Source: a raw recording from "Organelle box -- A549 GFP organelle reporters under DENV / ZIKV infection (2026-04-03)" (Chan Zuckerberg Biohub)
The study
Live A549 human lung adenocarcinoma cells, each well carrying one GFP-tagged organelle marker, were imaged in 3D every 6 h on a spinning-disk confocal, in two uninfected wells, a dengue-infected well and a Zika-infected well. Virus was added to the infected wells a few hours before filming; no dose is given.

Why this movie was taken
It is one field of an uninfected control well (A3), one of 17 control fields with this marker (wells A3, B3), for comparison with 9 dengue and 9 Zika fields. Fields of one well may overlap and are not independent replicates. Left, grey: GFP-tagged PNPLA2, a lipid-droplet marker, as a maximum projection that may not span the cells' whole depth; gamma 0.7, fixed contrast, brightest parts can saturate. Right: label-free phase of the same field, one plane, reconstructed from brightfield. Scale 0.352 µm per pixel. There are only 4 frames, at 0, 6, 12 and 18 h after the first, so cells can move, divide or detach unseen between them. There is no correction for bleaching, drift or focus. The archive's predicted nucleus and membrane channels are not shown.

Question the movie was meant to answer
Without virus, how do the PNPLA2 signal, cell shape and cell number behave over 18 h, as a baseline for infected wells?

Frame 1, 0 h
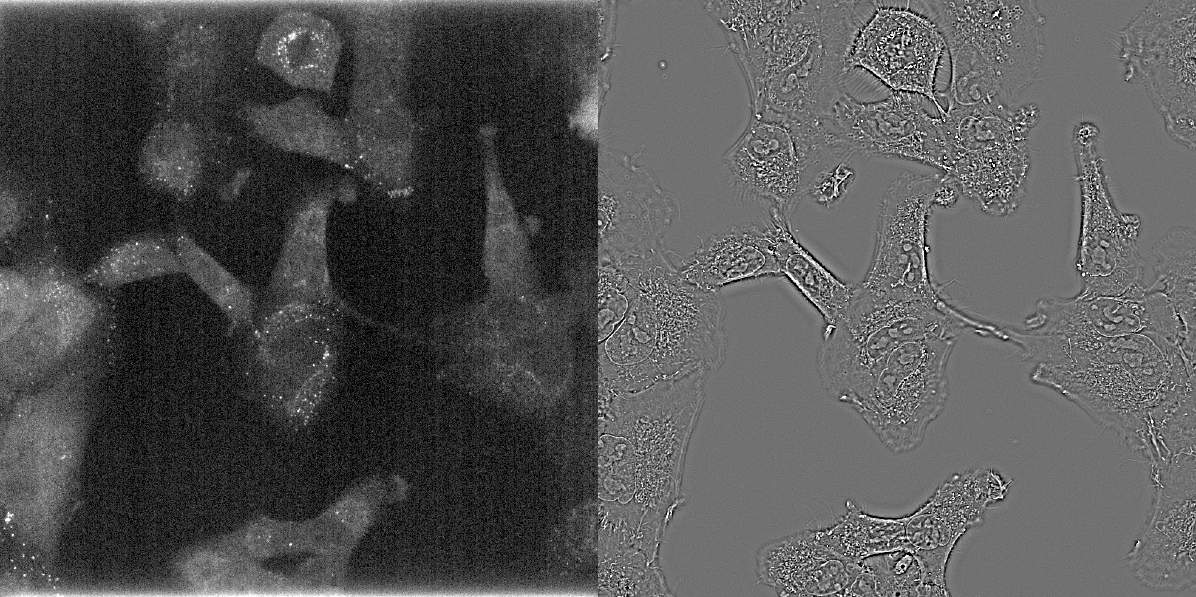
PNPLA2, also called ATGL, is the lipase that takes the first fatty acid off stored triglyceride. In other cells it moves between cytosol and endoplasmic reticulum and the surface of lipid droplets, where ABHD5 activates it and G0S2 or HILPDA restrains it (HILPDA: PMC5832925). The fatty acids it frees feed mitochondria, membranes and signalling. Dengue and Zika viruses are known to exploit droplets, through capsid binding and by driving their breakdown (PMC7662613), so these uninfected A549 cells show how the lipase pool varies without virus.

At the start the culture is sparse and healthy-looking, with cells covering roughly two thirds of the substrate. Most lie flat in small islands with clear nuclei and nucleoli. Some are stretched into spindles, and a thin process bridges two groups, probably a trailing tail or a remnant of earlier contact. One compact cell in the upper island has pulled in its margin and hangs on radial retraction fibres. In other cells such retraction begins mitotic rounding (PMC9106588), but no chromosomes are resolved here, so it could also be contracting without dividing.

Most PNPLA2 signal is diffuse, with scattered puncta that are probably droplet-associated lipase. Load differs between neighbours: the compact cell rings a dark nuclear area with bright puncta, and a central cell carries them around its nuclear region, while others have few. Cells at the left edge, and one just entering at the right edge, have far more diffuse lipase than the rest. Phase granules far outnumber puncta, so many are probably other organelles. Puncta show where the lipase sits, not how fast it works.

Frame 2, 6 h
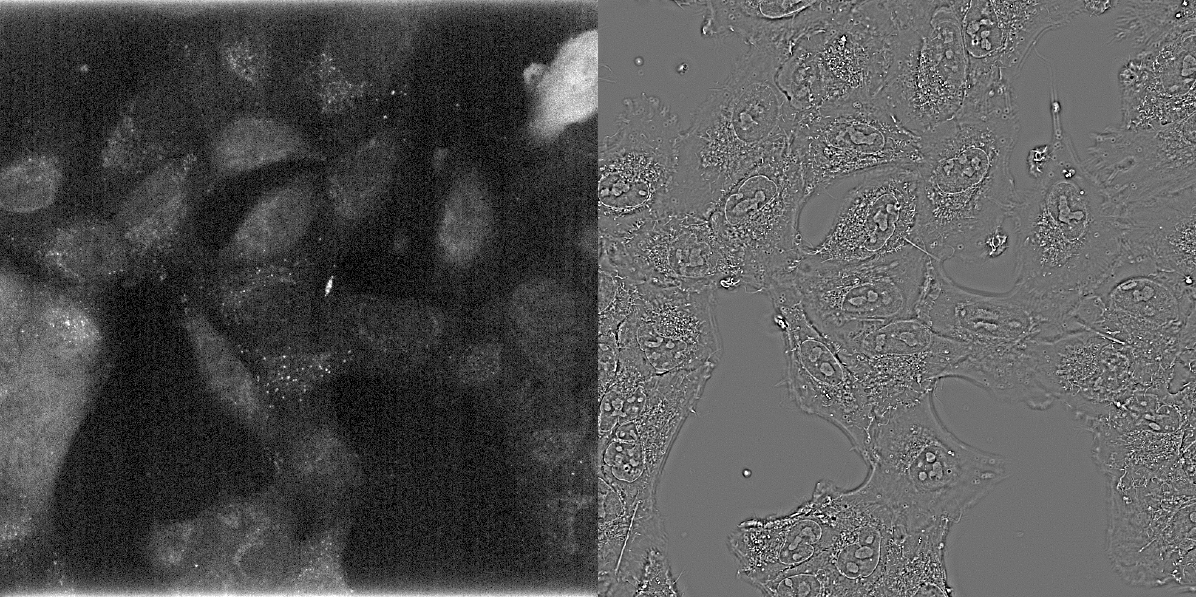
The islands have spread into each other and become a looser, more continuous sheet, covering about 80% of the substrate instead of 63%. Flat cells now fill much of the bare area between the central and right-hand groups, where only a thin process ran before. Migration and spreading explain most of this. Nuclei in view rise from about 23 to about 32, but no dividing cell is caught, so division cannot be separated from cells entering the field. The tapered cell on the right has shortened into a broader body, with a thin strand behind it that is probably a retraction fibre.

PNPLA2 is still mostly diffuse, and its bright puncta have become sparser, from about 9.7 to 6.1 per 1000 µm² of cell, partly because the cells have flattened over more area. The compact cell on retraction fibres, with its bright ring of puncta, is no longer recognisable; it may have respread, moved or divided. Puncta are now prominent in a central cell, perhaps the earlier droplet-rich one. A very bright, narrow cluster about 5 µm long lies on a thin strip of membrane where two dim cells meet, possibly lipase-coated droplets packed into a process, an aggregate or fluorescent debris. The very bright cell at the upper right was already partly visible, so its entry explains that local rise better than induction.

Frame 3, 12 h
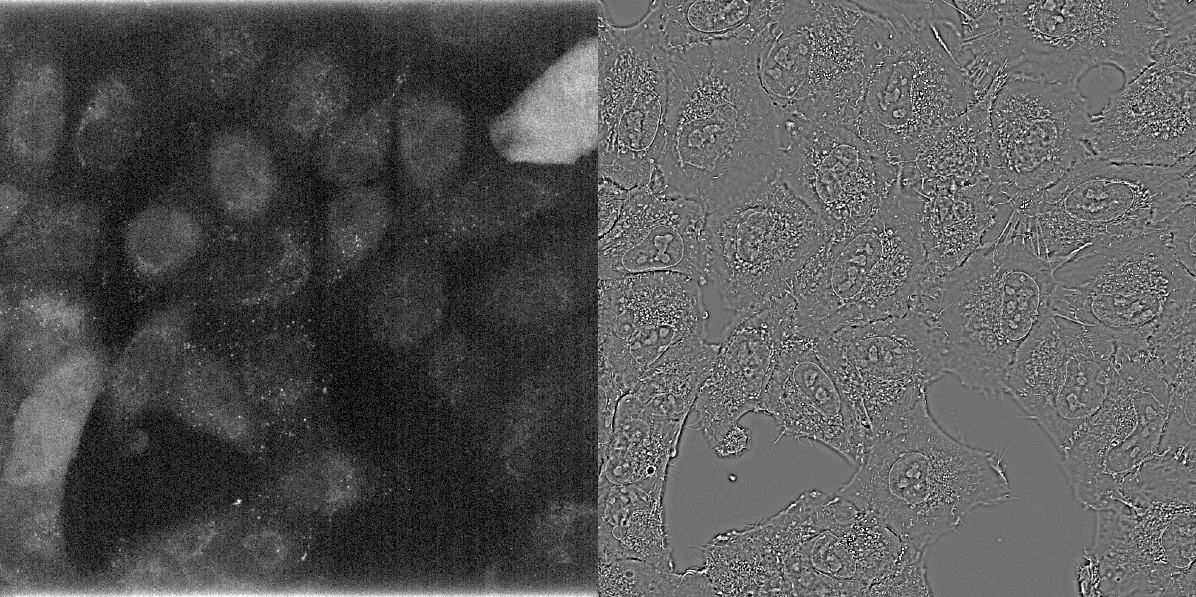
The A549 cells keep closing the sheet, which now covers about 92% of the substrate. The bare patches among the upper cells are nearly gone, leaving mainly two lower gaps, whose smooth concave edges suggest cells held under tension by their actomyosin. Fine parallel strands at several cell borders, mostly on the right, are probably retraction fibres left as neighbours shift. Nuclei in view number about 33, close to the count 6 h earlier, so spreading of existing cells, more than added ones, has closed the sheet in this interval. Again no mitotic cell is caught. A small granular knob projects into the left gap with only weak PNPLA2 signal, perhaps a retracting process or a cell fragment.

PNPLA2 stays mainly diffuse, and the bright puncta thin out a little more. The strong puncta of the central cell now look fainter and more scattered, and the narrow bright cluster between cells is gone. Droplet turnover or lipase release could explain this, but so could cell movement, flattening or focus. The brightest cells remain few: the upper-right one extends farther into view, and an elongated one beside the left gap stands where the left-edge cells were already nearly as bright. This looks like persistent cell-to-cell variation in expression, with no shared rise.

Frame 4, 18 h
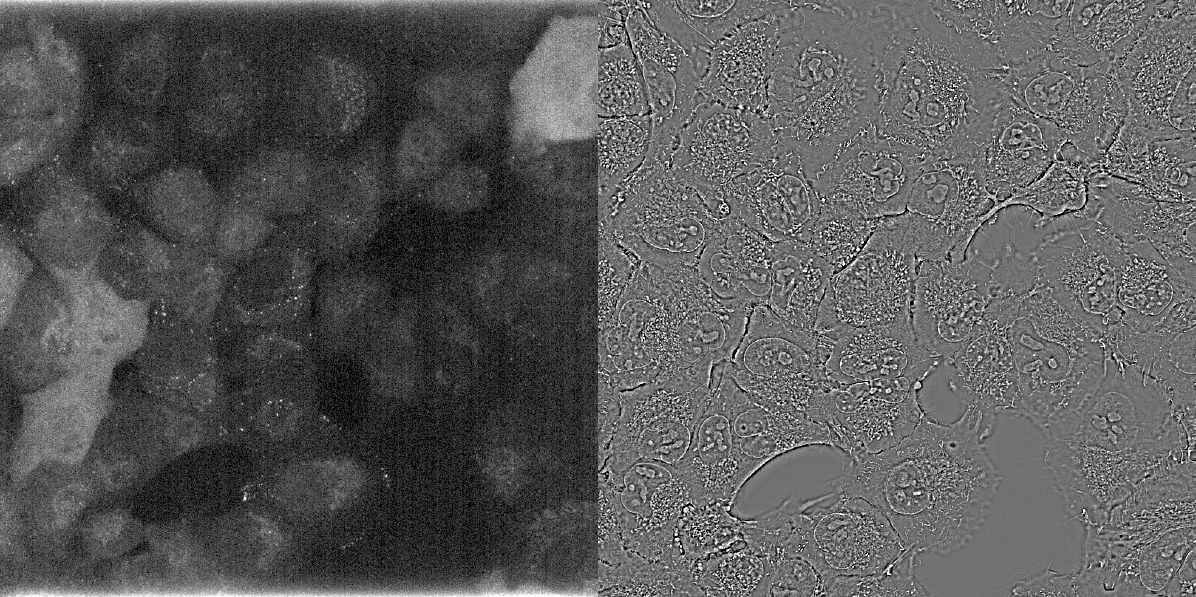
The A549 sheet is still filling in, but it also pulls open locally, as expected if spreading and contractile tension compete. Cells have advanced into the left gap, shrinking it to about a third, a small oval with a smooth, sharp rim, and the granular knob there is gone. A cell extension now splits a small pocket off the right gap. At the upper right a narrow, thick-edged cell has drawn in, with a long tail, and the sheet has parted beneath it at the site of the earlier fine strands. Fine fibres fan from the cell's edge across the opening, which is therefore not clean substrate; this supports reading the strands as retraction fibres. Nuclei in view rise from about 33 to about 47 while covered area barely grows, so the cells are packing. Several nuclei lie in close pairs, perhaps recent daughters or binucleate cells, which suggests proliferation, though no mitosis is caught.

PNPLA2 remains mostly diffuse. The elongated bright cell is now a broad, lobed bright area, perhaps a reshaped cell or two daughters; the upper-right cell stays bright. Nearby dim cells carry puncta in short arcs and a partial ring, probably perinuclear droplets. Bright puncta are now about half as dense per cell area as at the start, although diffuse signal has not fallen. Without virus, then, cells crowd, diffuse PNPLA2 stays uneven without a clear shared shift, and bright puncta grow sparser.

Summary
PNPLA2 frees fatty acids from stored triglyceride, and how much of it sits on droplets depends on partners that recruit or restrain it. In these uninfected A549 cells, most of the tagged lipase stays diffuse, with a minority in puncta that are probably on droplets. At 0 h the cells form separate islands; one compact cell, drawn in on radial retraction fibres, rings its nuclear area with puncta, and a central cell also carries many. By 6 h the cells have spread and joined the islands, and a narrow bright cluster lies where two dim cells meet. By 12 h the upper sheet is nearly continuous with little change in nuclear number, the cluster is gone and the central puncta look weaker. By 18 h the nuclei are clearly more numerous and closely packed, and the left gap has shrunk to a smooth oval, but the sheet has parted at the upper right beneath a retracted cell. Spreading and probably division fill the sheet. Diffuse lipase level remains a property of individual cells, while bright puncta become sparser across the field.

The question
This movie answers partly. The change in cell shape is clear: islands and spindle cells at 0 h become a sheet of mostly broad, flat, contacting cells, with coverage rising through about 63, 80, 92 and 96%. Nuclei in view go from about 23 to 32, 33 and 47 (hand counts, uncertain by a few), so the gain falls in the first and last intervals. No mitosis is caught, so division and immigration cannot be apportioned. Diffuse PNPLA2 is uneven and shows no shared rise: the field average climbs by about a third, mainly because cells cover more of it, while the median over cells ends near where it began. Bright puncta fall from about 9.7 to 4.7 per 1000 µm² of cell. Three other control fields, from both wells, fall by about half or more, so infected wells should not be judged against a flat baseline. Spreading, droplet consumption or dilution by division could explain it. Bleaching of the whole pool fits poorly with steady diffuse signal, but focus and a projection of uncertain depth are not excluded. One field cannot define the control range.

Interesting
1. At 12 h, diffuse PNPLA2 over most nuclei equals or slightly exceeds that in the cytoplasm just around them, and both usually exceed the thin cell margin. Cell thickness is the likeliest cause; a nuclear pool or cleaved GFP is possible. Confidence is moderate in the pattern, low in the cause. Optical sections with a nuclear dye and an anti-GFP blot would test this.

2. A few cells are far brighter than their neighbours from 0 h on. Left-edge ones show clear puncta at 0 and 6 h, but the brightest, at the upper right, shows few. Excess lipase may outnumber droplet binding sites, or the tag may be expressed unequally; glare could hide puncta. Confidence is high in the brightness, low in the cause. Staining droplets and measuring raw intensities, with and without oleate, would help.

3. The crowding sheet parts at the upper right by 18 h, where strands ran at 12 h. Fibres fanning from the narrow cell beside it favour retraction of that cell over loss of a cell. Confidence is high in the opening, moderate in retraction, low in its trigger. Imaging every few minutes, with and without myosin inhibition, would test this.

4. Bright puncta thin out as cells crowd, without loss of diffuse lipase. In fibroblasts, droplet number and placement vary with the cell cycle (PMC6469922); nutrient use is another possibility. Confidence is moderate in the decline, low in the cause. A droplet dye and focus-locked stacks would separate droplet loss from lipase release.

